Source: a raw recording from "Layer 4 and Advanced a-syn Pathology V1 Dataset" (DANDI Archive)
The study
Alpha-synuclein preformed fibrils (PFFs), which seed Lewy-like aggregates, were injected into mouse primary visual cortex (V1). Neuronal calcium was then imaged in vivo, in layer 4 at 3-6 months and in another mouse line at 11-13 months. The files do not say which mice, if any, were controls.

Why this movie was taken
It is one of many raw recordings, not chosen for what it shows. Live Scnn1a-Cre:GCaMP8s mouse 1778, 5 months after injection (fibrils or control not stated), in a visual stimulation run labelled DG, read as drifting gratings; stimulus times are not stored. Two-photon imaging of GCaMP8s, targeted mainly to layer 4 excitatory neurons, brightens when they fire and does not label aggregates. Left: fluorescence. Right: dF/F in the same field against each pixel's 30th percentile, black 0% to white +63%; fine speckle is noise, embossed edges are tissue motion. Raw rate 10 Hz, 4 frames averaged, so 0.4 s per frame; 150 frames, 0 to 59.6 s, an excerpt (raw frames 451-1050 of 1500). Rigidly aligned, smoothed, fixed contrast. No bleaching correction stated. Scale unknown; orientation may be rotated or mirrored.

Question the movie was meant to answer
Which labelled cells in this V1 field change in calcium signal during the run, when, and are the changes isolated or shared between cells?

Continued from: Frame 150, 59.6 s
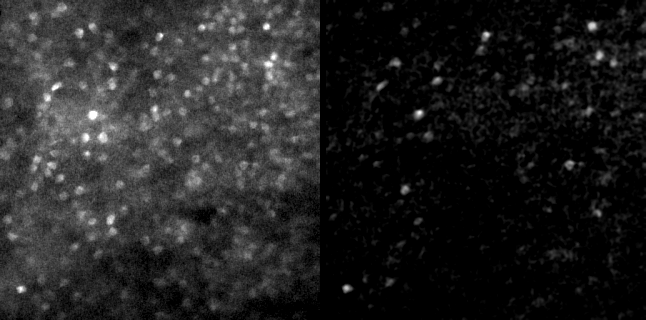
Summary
Layer 4 neurons in V1 receive visual input from the thalamus and from one another. When they spike, calcium enters and GCaMP8s brightens; the signal fades as calcium is cleared. Over 60 s, activity passed between small, changing groups among mostly quiet cells. Right-half neurons overlapped around 1.6–2.4 s and were largely quiet by 3.6 s. An elongated neuron was active at 0.8–3.6 s, around 9–13 s and again near 43.6 s. About twenty neurons were active together near 14.8 and 54.4 s, and at least eight near 20.0 s. A few upper-left and upper-central neurons came on together near 4, 24, 36 and 48 s. A resting-bright neuron left of centre burst near 18, 22, 26, 30, 34.4, 37.5 and 41.6 s. The lower-left neuron was strongly active near 9.2, 26.8, 33.2, 41.2 and 46.4 s, with moderate bouts between. Two resting-bright left-side neurons overlapped at 52.8–55.2 s, then fell out of step. The diffuse signal rose and fell throughout, most regularly about every 4 s, and probably reflects neuropil activity.

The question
Largely yes. Many scattered labelled neurons change, at times spread across the run, while most are quiet in any one frame. Both patterns occur. An upper-left neuron at 16.8 s responded largely alone. Changes were shared near 14.8, 20.0, 34.4–34.8, 54.4 and 59.6 s, though durations often differed, and one small ensemble recurred at multiples of about 4 s. Best supported are responses that stand out while the diffuse signal is low, such as 9.2, 25.2 and 34.4 s. Motion makes weak changes uncertain at 8.8, 26.8–27.2, 36.0, 44.8–45.2 and 56.0 s. The 4 s rhythm suggests, but without stimulus times cannot prove, that gratings paced the activity. Tuning cannot be judged; without treatment or a comparison, neither can a synuclein effect.

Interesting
The diffuse signal carried a rhythm of about 4 s that kept the same phase across the run, and some neurons followed it. A spontaneous recording from the same mouse, a month earlier, showed no such steady phase, but neither did a second grating run from this mouse. A stimulus cycle is therefore plausible, with moderate confidence. Aligning the full run to stimulus times and recording in darkness would test it.

The same few upper-left and upper-central neurons reassembled several times. Similar tuning or recurrent wiring could explain this; I am confident that they recurred, not why. Neuropil-corrected traces over the whole run, trial-shuffled correlations and paired recordings would separate these.

The field-wide swings scaled with local brightness, while resting somata kept their pattern and most of their contrast. That argues against stray light and repeated focus shifts and favours neuropil calcium, which in other V1 recordings is highly coherent over at least 200 µm and depends on brain state [PMC5519560]. Small focus changes remain possible. A calcium-insensitive red marker and running and pupil records would separate visual, arousal and motion contributions.

